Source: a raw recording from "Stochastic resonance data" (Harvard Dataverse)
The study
The authors combine perforated-patch current clamp with calcium imaging in isolated rabbit sinoatrial node (heart pacemaker) cells, injecting sine-wave or noise currents of different amplitudes to examine the role of stochastic resonance.

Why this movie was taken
It is one of forty recordings made to compare cells before and during injected current; it was not chosen for what it shows, and some recordings may be repeats on one cell. Top panel: calcium indicator fluorescence (dye not recorded), grey, fixed contrast, gamma 0.75. Bottom panel: same field as smoothed dF/F, black 0 to white 1.46, gamma 0.8, relative to each pixel's slowly varying 25th percentile; relative values only. There are 500 frames of 40 ms, 0 to 20 s, each averaging 16 camera frames (400 per second, inferred from voltage), binned 2x2. No stimulus for 0-10 s (frames 1-250), the cell's own baseline; 50 pA white-noise current through the patch pipette for 10-20 s (frames 251-500). No drug is listed; voltage is not shown. Pixel size unknown. Other cells or debris may be in view. Movement or focus shifts also appear in dF/F; straight steps or fine grids are probably camera artefacts, and the stack may have been filtered in time.

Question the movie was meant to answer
What is the cell's calcium activity like at baseline, and does it differ in timing, size or location during the noise current?

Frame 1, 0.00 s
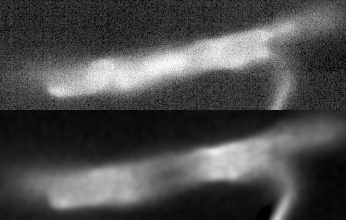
This is an isolated rabbit sinoatrial node cell, a long, slender pacemaker cell with tapering ends. A thin curved process near one end is probably a branch of the same cell, though it could belong to a neighbour. In such cells, the membrane drifts toward threshold through the funny current, sodium-calcium exchange and calcium channels. Meanwhile, ryanodine receptors leak local calcium releases from the sarcoplasmic reticulum, and the exchanger turns these into depolarising current. Each action potential then opens L-type channels and triggers cell-wide release, after which SERCA and the exchanger clear the calcium. The experiment asks whether noise current injected from 10 s changes this rhythm, as stochastic resonance would predict if fluctuations help a weak pacemaker reach threshold.

With no stimulus yet, the cell is already calcium-loaded: dF/F is raised along almost its whole length and in the curved process, so this is probably a global transient caught partway rather than an isolated local release. One frame cannot say whether calcium is rising or falling. The middle segment is bright in raw fluorescence but weak in dF/F, perhaps a nucleus or thick region with high resting signal and a smaller or slower response. The process's strong dF/F may partly reflect contraction moving it.

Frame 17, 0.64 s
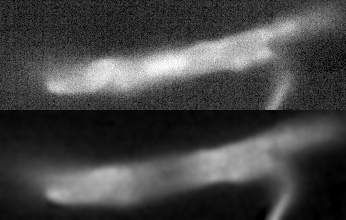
The cell clears one calcium transient, fires another without stimulation and is already clearing that one by 0.64 s, so it is cycling on its own, with roughly 0.6 s between similar states. Most of the first transient is gone by 0.12 s and little remains by 0.20 s, as expected of SERCA reuptake plus exchanger extrusion.

Diastole is brief. A faint spot at 0.32 s is followed at 0.36 s by a clear local release beside the middle, on the side away from the curved process, which persists while smaller patches join it by 0.44 s. These are probably late-diastolic ryanodine-receptor releases. By 0.52 s the middle is bright while both ends lag; by 0.56 s calcium peaks along the whole cell. This uneven rise suggests merging local releases or a short wave, with an action potential probably recruiting the rest; without voltage, the order is uncertain.

A dim oval ringed by bright cytosol at 0.52 s strengthens the nucleus interpretation. By 0.64 s dF/F has fallen by more than a third, and the middle is again weaker than the flanks, perhaps because it released first and is already recovering.

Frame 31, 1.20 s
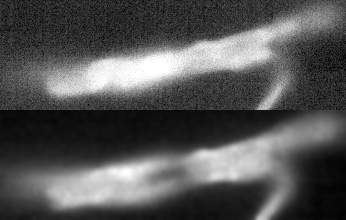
The cell completes another unstimulated cycle. SERCA and the exchanger probably do most of the clearing, with dF/F more than halved by 0.72 s and near baseline by 0.84 s. Diastole is quiet at 0.92 s, then a small discrete release lights up by 1.00 s in the half toward the curved process. By 1.12 s two stronger patches flank the dim oval, while both ends are still nearly at rest.

The first spot lies beside the larger patch, so it may have seeded a short wave. The earliest site also differs from the last cycle, as expected if ryanodine-receptor clusters fire with some randomness. By 1.20 s both ends are high, probably too fast for a diffusing wave alone, so an action potential probably synchronised the release. The middle-first pattern repeats about 0.6 s after 0.52 s.

The oval stays dim while the cytosol around it is high, as expected of a nucleus whose calcium signal is smaller or slower than the cytosol's.

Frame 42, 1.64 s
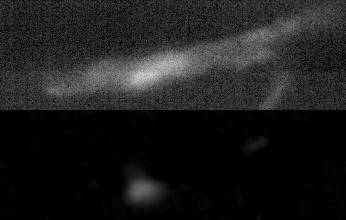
The cell clears the previous transient and then begins its next calcium build-up from a new place. dF/F falls steeply by 1.36 s, is faint at 1.44 s and is at baseline by 1.56 s, consistent with SERCA and exchanger removal.

At 1.28 s the dimmer zone is wider than the oval and includes cytosol that had been bright, while both flanks stay high. This supports early recovery as suspected at 0.64 s: the middle releases first and also seems to recover first. The oval still looks like a nucleus, staying bright in raw fluorescence after the cytosol dims.

By 1.64 s one discrete patch has lit beside the oval, on the side away from the curved process, with a fainter separate one near the branch point. These are probably ryanodine-receptor releases. The main site differs from the 1.00 s release but lies near the 0.44 s patch, so the middle may hold several competing initiation sites. The cell's ends remain at rest, so no global transient has begun.

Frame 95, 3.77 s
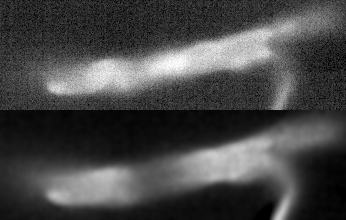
The cell keeps a very regular baseline rhythm, firing four more beats at intervals of 0.61 to 0.64 s, and calcium is high along most of its length just after the last of them. Each transient collapses within about 0.2 s, consistent with fast SERCA and exchanger clearance. Before each of these beats the strongest local release, probably from ryanodine receptors, grows beside the oval on the side away from the curved process (1.64, 2.36, 2.97 and 3.57 s), with fainter spots elsewhere. The cell therefore reuses this site on successive beats, although the 1.00 s release shows it is not obligatory. Before the last beat, faint spots at 3.53 s become a broad patch there by 3.61 s, and both ends fill by 3.69 s, suggesting that an action potential recruited them.

By 3.77 s the early-releasing region has already dimmed between bright flanks, strengthening the early-recovery idea. The oval stays bright in raw fluorescence, as a lagging nucleus might. The curved process has shifted sideways after calcium rose, probably pulled by contraction, so some of its dF/F reflects movement.

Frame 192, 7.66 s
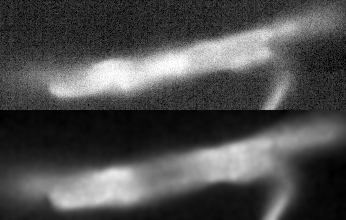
The cell keeps beating without stimulation, but its rhythm slows slightly by itself: beats come every 0.59 to 0.64 s until about 4.9 s, then every 0.66 to 0.70 s. The first longer gap, 0.70 s, contains a discrete release beside the oval, toward the curved process, that appears at 5.29 s, brightens by 5.37 s and fades by 5.45 s before the beat rises at about 5.55 s. A local ryanodine-receptor release can thus fade without immediately triggering a beat even at baseline.

Clearance by SERCA and the exchanger again returns calcium to rest by 7.33 s, but a faint residue outlasts the flanks around the oval until 7.25 s. This supports a slowly equilibrating nucleus, and means that early recovery cannot describe the entire middle.

The next release starts at 7.37 s beside the oval, toward the curved process. By 7.49 s that spot has given way to a neighbour slightly farther along, as a short wave or sequential firing could produce, with a separate strong release near the branch point. Patchy calcium reaches both ends by 7.58 s, probably through an action potential. Initiation sites and intervals thus vary without noise current, a variability the stimulated period must be judged against.

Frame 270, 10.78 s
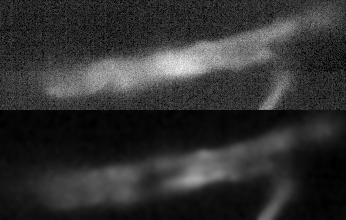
The cell keeps its slowed baseline rhythm of about 0.66 s to 10 s, and after the noise current starts it shows the same sequence of local release, global transient and clearance. Even before noise, at 7.98 s, a local release beside the oval fades within one to two frames and others take over before the beat. Faint patches around the oval at 10.14 s grow by 10.22 s into release along its rim, strongest toward the curved process. Calcium is high throughout by 10.30 s and low again by 10.46 s, so SERCA and exchanger removal looks about as fast as at baseline. The oval stays dimmer at the peak and holds a faint residue at 10.54 s, which further supports a nucleus.

The next release appears by 10.70 s on the same side of the oval, a site also used at baseline, so noise has not obviously moved initiation. This beat starts only about 0.54 s after the last, shorter than any of the 14 baseline intervals (0.59 to 0.70 s). By 10.78 s both ends are moderately raised while the middle is only somewhat brighter, a more even rise than at 1.12 s. Noise may be helping the membrane reach threshold, but one early beat without voltage cannot show it.

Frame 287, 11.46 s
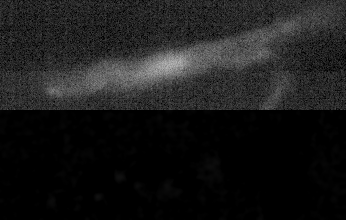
The cell finishes one early beat, then starts a strong local calcium release that dies out without triggering a cell-wide transient. The early beat's transient peaks near 10.82 s about 14% below the baseline average, perhaps because the sarcoplasmic reticulum had less time to reload; it is already falling by 10.90 s, and SERCA and the exchanger bring dF/F to rest by 11.14 s, after a faint residue over the oval.

From 11.18 s calcium rises on the oval's side toward the curved process, strongly by 11.22 s and with a crescent-shaped front. By 11.34 s the front has advanced less than a cell width that way and spans the cell, as a short ryanodine-receptor wave would, while calcium behind it falls. At 11.26 s the other half and both ends also rise faintly, then fade; the curved process stays near rest. By 11.46 s the whole cell is quiet, with no global transient in between.

This release comes early, about 0.43 s after the last beat began, and is much larger than the one that faded at 5.37 s. The faint wider rise could be a depolarisation that stayed below threshold. Noise current may have opposed it, or exchanger current may have been too weak or too early, which tempers my suggestion that noise was helping.

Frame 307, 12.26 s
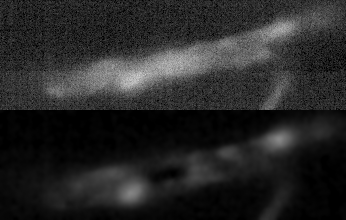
The cell recovers from the failed release, fires a full beat, then clears it and starts another, so the failure delayed the rhythm rather than stopping it. At 11.58 s the strongest release is beside the oval, on the side away from the curved process, with smaller patches toward the branch point. Cytosol just across the oval, where the aborted wave ran at 11.22 s, stays dark, perhaps because its sarcoplasmic reticulum or ryanodine receptors had not recovered. Calcium is high throughout by 11.66 s and already falling by 11.74 s, when the curved process has shifted, probably pulled by contraction. Global transients are thus roughly 0.85 s apart, against 0.59 to 0.70 s at baseline.

SERCA and exchanger clearance again takes dF/F to near rest by 11.98 s, and one weak release beside the oval at 12.02 s fades. By 12.26 s strong releases appear beside the oval and near the branch point, over a faint rise that reaches both ends and probably marks an action potential starting. The previously dark cytosol now participates, as recovery would allow. This beat follows the last by about 0.64 s, a normal baseline interval, so noise is not clearly speeding this cell.

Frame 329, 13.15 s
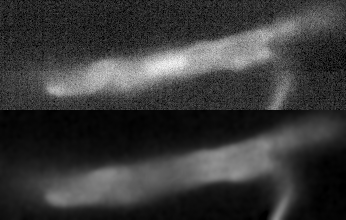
The cell fires its largest transient so far, then answers a hesitant diastole with another abrupt beat of ordinary size. By 12.30 s, one frame after local patches, calcium is high end to end, peaking about 13% above the baseline average; an action potential is the likely synchroniser. SERCA and exchanger removal brings dF/F to rest by 12.75 s, the oval clearing last, as a nucleus would.

At 12.83 s calcium rises faintly in both halves at once, then largely fades while local releases grow on both sides of the oval and near the branch point. Noise current may have briefly depolarised the membrane and opened some calcium channels without firing a full action potential, though scattered ryanodine-receptor releases could look similar. A faint cell-wide rise, as at 12.26 s, is therefore not by itself a sign of an action potential.

By 12.99 s mainly one release remains, away from the curved process. One frame later, at 13.03 s, both ends are bright, too fast for a wave, so an action potential probably synchronised release. The gap of about 0.73 s is only slightly beyond the baseline range, and the transient is no larger than usual. dF/F about halves by 13.15 s.

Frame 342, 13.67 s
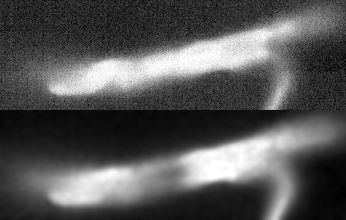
The cell returns to a near-baseline beat during noise, and this time a local release clearly precedes the cell-wide transient. SERCA and exchanger clearance leaves only a trace by 13.31 s, with the cytosol just beside the oval, away from the curved process, already darker than the oval. Release restarts in that region at 13.51 s, on the same side as at 12.99 s. Its ryanodine receptors and sarcoplasmic reticulum may have recovered earliest because they fired first in the previous beat.

By 13.59 s calcium has spread along both sides of the oval, as a short wave or recruitment of nearby release sites could produce, while both ends remain near rest. By 13.67 s the ends and curved process are high, so an action potential probably synchronised release. The dim middle includes early-firing cytosol as well as the oval, fitting early recovery plus a lagging nucleus.

Strong transients are about 0.6 s apart, so noise is not consistently slowing the cell, and release can still build up locally before the global rise.

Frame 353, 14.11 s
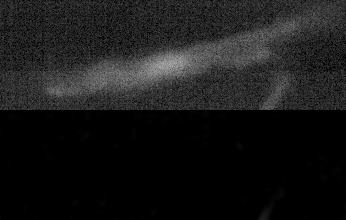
The cell clears its global transient, then makes a weak attempt at the next release that fades, leaving it quiet for now. SERCA and exchanger removal more than halves dF/F in most regions by 13.75 s and leaves only a trace by 13.95 s, mainly over the oval, as a slowly equilibrating nucleus would. The curved process swings back as calcium falls, consistent with relaxation after contraction.

At 14.03 s faint patches appear near the oval and toward the branch point, over a very slight rise in both halves. They are gone by 14.07 s, and no global transient followed. Scattered ryanodine-receptor releases could do this, or noise current may have briefly depolarised the membrane without reaching threshold, as suspected at 12.83 s.

By 14.11 s, about 0.44 s after the high-calcium frame, dF/F is flat. At the same phase near 1.64 s and 13.51 s, clear local release was already under way, but the cell was equally flat at this phase in one unstimulated diastole, at 9.38 s. This silence alone is therefore no sign of an effect of noise; the cell's own release variability is enough to explain it.

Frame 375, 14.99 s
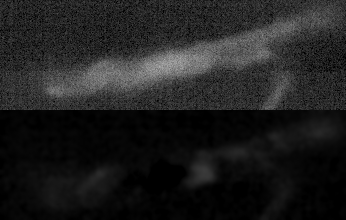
The quiet diastole does end in a full beat, and the cell then enters another slow diastole. By 14.35 s calcium is high from end to end, roughly 0.7 s after the last high-calcium state, so the weak attempt at 14.03 s went with a modest delay rather than a missed beat. Near 14.43 s the tapered tip draws inward and the curved process shifts, as contraction would cause.

The oval is sharply dark within bright cytosol at 14.35 s. It peaks one frame later, together with the cytosol, at only about half the cytosol's dF/F, and then falls more slowly, so it is brighter than its surroundings by 14.59 s. A nucleus exchanging calcium through its pores would clear late like this, while its high resting fluorescence may make the rise look small. SERCA and exchanger clearance leaves dF/F nearly flat by 14.75 s.

A small release at 14.83 s, away from the curved process, fades into scattered weak patches rather than growing. By 14.99 s a modest release sits across the oval, over a faint rise in both halves. That could be an action potential starting or another subthreshold depolarisation by noise, as suspected at 12.83 s.

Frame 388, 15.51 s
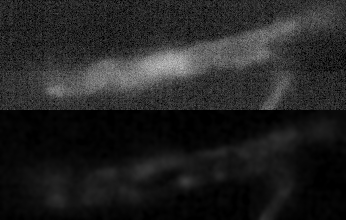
The faint cell-wide rise at 14.99 s did lead into a full beat, and the cell then clears that calcium and starts another diffuse rise. By 15.07 s calcium is high from end to end, fast enough that an action potential probably synchronised it. With little local release beforehand, the cytosol flanking the oval shows no early dimming then or at 15.15 s, fitting the idea that early recovery in other beats followed early firing.

SERCA and exchanger removal more than halves dF/F by 15.15 s. The oval goes from dark to brighter than the cytosol by 15.23 s and alone holds calcium at 15.35 s, as a late-equilibrating nucleus would.

Diastole is almost silent at 15.43 s. By 15.51 s calcium rises faintly along the cell's margins, around the oval and at both ends, with only a small spot beside the oval. At this phase near 1.64 s, the ends were still at rest. Calcium-channel entry, perhaps prompted by noise, could explain this, but whether it reaches threshold is not yet visible.

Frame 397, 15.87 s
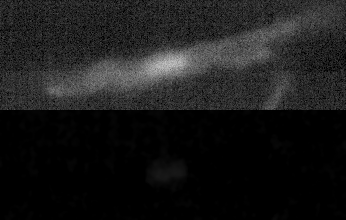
The faint rise along the margins did reach threshold: calcium jumps from barely raised to high along the whole cell and curved process within one 40 ms frame. That is too fast for a wave and preceded by only small spots, so an action potential, with L-type calcium entry triggering ryanodine-receptor release everywhere, is the likely cause. This beat comes about 0.52 s after the previous one, shorter than any baseline interval (0.59 to 0.70 s). Noise current may have pushed the membrane to threshold before local release built up, but without voltage a spontaneous early beat remains possible. The transient is close to baseline size despite the short interval, so the sarcoplasmic reticulum had evidently reloaded well.

Cytosol flanking the oval again shows no early dimming. SERCA and exchanger clearance more than halves dF/F by 15.71 s and leaves little by 15.79 s. The oval, dark at 15.55 s, alone retains calcium by 15.87 s, as a slowly equilibrating nucleus would, with no new local release yet.

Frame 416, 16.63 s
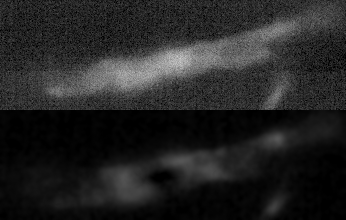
The cell fires a second early beat from a diffuse start, and this one is clearly weak. Calcium is faintly raised along both halves, both ends and the curved process from 15.95 to 16.03 s, with only small spots beside the oval and toward the branch point; it then rises end to end by 16.11 s, probably synchronised by an action potential. The beat starts about 0.53 s after the last, and dF/F peaks about a quarter below the baseline average. Two short intervals in a row may have left the sarcoplasmic reticulum underfilled or its ryanodine receptors refractory, though a weaker trigger is possible. SERCA and exchanger removal leaves little by 16.27 s.

At 16.11 s the dimmer middle includes cytosol beside the oval as well as the oval itself, although little local release had been visible there. Early firing is therefore not the only route to dimming there.

From near-silence at 16.39 s, patches on the side away from the curved process at 16.47 and 16.55 s are probably ryanodine-receptor releases. By 16.63 s calcium rises on both sides of the still-dark oval, near the branch point and in the curved process, while the ends barely respond. So far noise accompanies irregular timing rather than steady acceleration.

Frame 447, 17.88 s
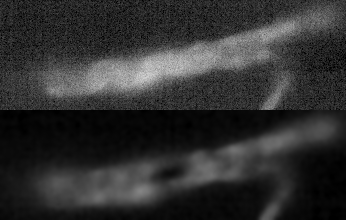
The cell fires two more weak beats that build slowly from local release, then one large beat that starts almost all at once. From 16.63 to 16.71 s ryanodine-receptor release probably spreads around the oval before the whole cell rises by 16.75 s. The next beat repeats this after only about 0.56 s: two discrete patches flank the oval at 17.11 s, the side away from the curved process dominates by 17.19 s, and calcium is high end to end by 17.31 s. Both transients peak 20 to 25% below the baseline average, perhaps because local release had already drawn on the store or left receptors refractory. The early-releasing cytosol is much dimmer than the flanks at 17.31 and 17.39 s, again supporting early recovery there. SERCA and exchanger removal leaves only a trace by 17.56 s.

Diastole is then silent until one small release beside the oval at 17.76 s, joined by weak patches at 17.84 s. By 17.88 s mottled calcium spans the whole cell and curved process, while the nucleus-like oval lags. Such small releases could not spread this far so fast, so an action potential probably opened L-type channels everywhere. Noise may have prompted it, yet the interval is about 0.6 s, so this beat is not clearly early.

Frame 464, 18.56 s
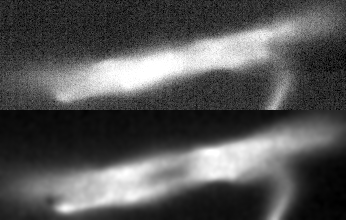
The cell regains full-sized transients and, about 0.6 s after one beat, fires another, so both size and rhythm are back close to baseline. The first transient peaks at 17.92 s slightly above the baseline average; SERCA and exchanger removal takes dF/F from still high at 18.00 s to low by 18.12 s, with the nucleus-like oval clearing last, by 18.32 s. This recovery follows the quiet diastole before it, as a refilled sarcoplasmic reticulum would allow.

Tiny spots toward the branch point at 18.32 s are probably ryanodine-receptor releases. By 18.44 s a stronger, crescent-shaped release curves around the oval's end facing the curved process, with smaller patches across the oval and a streak past the branch point; the opposite end is still at rest. By 18.48 s a fainter rise spans the cell, and by 18.56 s calcium is high end to end, probably synchronised by an action potential.

This second transient is of ordinary size. The tapered tip draws inward with it, as contraction would do. Cytosol beyond the crescent is among the brightest, while only the oval and its immediate surroundings are dimmer, giving early recovery limited support here.

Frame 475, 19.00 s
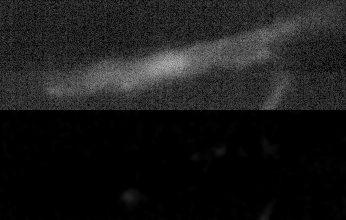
The cell clears the last transient promptly, then begins another diastole with only weak, scattered release. dF/F roughly halves by 18.64 s and the cytosol is near rest by 18.84 s, about the same time course as at baseline, so SERCA and exchanger removal shows no change late in the noise. The oval goes from dark to brighter than the cytosol by 18.72 s and alone holds calcium at 18.84 s, again as a slowly equilibrating nucleus would. The tapered tip moves back outward as the cell relaxes.

After near-silence at 18.92 s, a faint release beside the oval at 18.96 s gives way by 19.00 s to small spots beyond the oval on the side away from the curved process, with fainter ones toward the branch point, probably independent ryanodine-receptor releases. At the same time after the previous peak (18.36 s) only a small streak toward the branch point was visible, so this build-up is not clearly late or weak. Its sites differ from the last beat's, as they have from beat to beat throughout, and none has yet spread. Whether one will grow into a wave or the membrane will reach threshold first is not yet decided.

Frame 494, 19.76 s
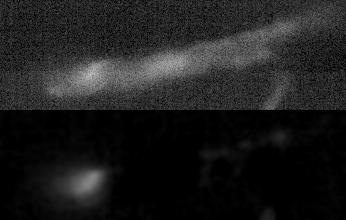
The scattered build-up ends in a full beat, and the next diastole then produces a strong local release at an unusual site. By 19.12 s calcium is faintly raised in both halves, with patches past the oval and the branch point; by 19.24 s it is high end to end, probably synchronised by an action potential. This is about 0.68 s after the last beat, within the baseline range. SERCA and exchanger removal again leaves only the nucleus-like oval raised by 19.52 s.

At 19.64 s a faint release appears near the tapered end and is already strong by 19.68 s. By 19.76 s a slanted front lies less than a cell width closer to the oval, trailing dimmer calcium, as a ryanodine-receptor wave travelling inward would. Fainter patches near the oval at 19.64 and 19.68 s fade, and a weak ring with a dark centre remains beyond it, perhaps a second wave fading as it spreads. Earlier strong releases mostly began beside the oval, and no baseline diastole showed comparable release at this end. Noise may favour this site, but the cell's own variability could too. Most cytosol is still at rest, so it is unclear whether this wave will trigger a beat or fail, as at 11.34 s.

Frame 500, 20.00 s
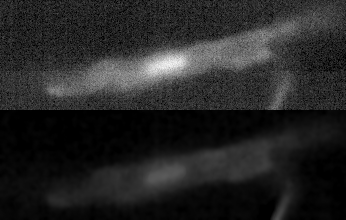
The cell does fire a full beat: within one 40 ms frame of the local wave near the tapered end, calcium is high along the whole cell and curved process by 19.80 s. A wave that had moved less than a cell width in 120 ms could not do this, so an action potential probably opened L-type channels throughout. The wave may have helped through sodium-calcium exchange current, or noise may have reached threshold independently.

dF/F climbs further by 19.84 s, while the tip draws inward with contraction. Cytosol near the wave's origin stays dimmer, fitting early recovery, though movement could contribute. SERCA and exchanger removal roughly halves dF/F by 19.92 s; the nucleus-like oval peaks with the cytosol but falls more slowly, so it outshines the cytosol by 20.00 s.

This beat starts about 0.6 s after the last, near baseline. Across these notes, noise accompanies more irregular timing (0.52 to 0.85 s, against 0.59 to 0.70 s before), one failed wave and a few weak transients, including three in a row from 16.1 to 17.4 s, without obvious change in clearance or consistent acceleration. Starting sites varied in both periods, and one cell cannot establish stochastic resonance.

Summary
This rabbit sinoatrial node cell paces itself throughout. From known work, ryanodine-receptor releases late in diastole drive sodium-calcium exchange current, which helps the membrane reach threshold, and their random timing contributes to beat-to-beat variation (PMC3695077); each action potential then triggers cell-wide release, and SERCA and the exchanger clear it. The movie fits this. Weak patches appear near an oval, probably the nucleus (0.36, 1.00, 1.64, 3.57, 7.37 s), then calcium rises from end to end, too fast for a wave, and falls by 90% within about 0.2 s.

Before noise, 15 beats rise between 0.5 and 9.6 s, every 0.59-0.70 s, slowing slightly from about 0.62 to 0.67 s near 5 s. From 10 s, with noise current, 16 beats follow at 0.52-0.85 s. One strong local wave fails (11.18-11.42 s), giving the longest gap; a smaller release also faded before a beat at baseline (5.29-5.41 s). Some beats during noise begin almost everywhere at once (15.51-15.55, 17.88 s), others build slowly (16.59-16.75, 17.11-17.31 s). The cell contracts with its transients, pulling the tip and curved process.

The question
Partly answered. At baseline the cell beats regularly, with variable local releases mostly beside the oval. During noise the mean interval barely changes (0.65 s before, 0.64 s during), but spacing becomes more irregular (standard deviation 0.03 s before, 0.09 s during): about 0.85 s across the failed wave, and 0.52-0.54 s before the beats near 10.8, 15.5 and 16.1 s. Size also becomes less uniform. Baseline peaks stay within about 8% of their mean, whereas the beat at 10.8 s is about 14% smaller, three in a row (16.1, 16.8, 17.4 s) are 20-25% smaller, and that at 12.3 s is about 13% larger. Three of the four weak beats follow short intervals, so incomplete store reloading is plausible. Clearance does not change. Location is inconclusive: the strong release near the tapered end (19.68-19.76 s) has no baseline match there, but sites varied at baseline too. Another recording in the set (578, 50 pA) shows a slowly firing cell with about two beats in the 10 s before noise and about six during it, so an effect of noise may depend on the cell's starting rate. Without voltage, repeats or an unstimulated time control, noise cannot be named as the cause here.

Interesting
1. The oval's dF/F is about half the cytosol's and peaks within about one frame of it, but falls more slowly (half-time about 0.14 s against 0.08 s), so it outlasts the cytosol (14.59, 20.00 s). It is probably a nucleus; slower nuclear decline is known in ventricular myocytes (PMC4405540). I am confident in the slow decline, less in the identity, and its high resting fluorescence may shrink its dF/F. A DNA stain with line scanning would test it.

2. A wave failed by 11.42 s, yet one near the tapered end was followed by a beat within 40 ms (19.76-19.80 s). The failed wave began only about 0.43 s after the previous beat started, the other about 0.46 s after, so timing alone does not explain the difference. A local release's effect may depend on membrane voltage at that moment. Confidence is low, from two events. Aligning voltage with calcium, or triggering local release by uncaging at set voltages, would test this.

3. Cytosol that releases early looks dimmer than the flanks at the global peak (3.77, 13.67, 17.31 s). Across all 31 beats, more early release beside the oval, away from the curved process, goes with a lower relative peak there (rank correlation -0.78), possibly from local store depletion or receptor refractoriness. Confidence is moderate, because 16.11 s fits poorly and movement or the nucleus contributes. Imaging store calcium with a low-affinity indicator while blocking contraction would help.

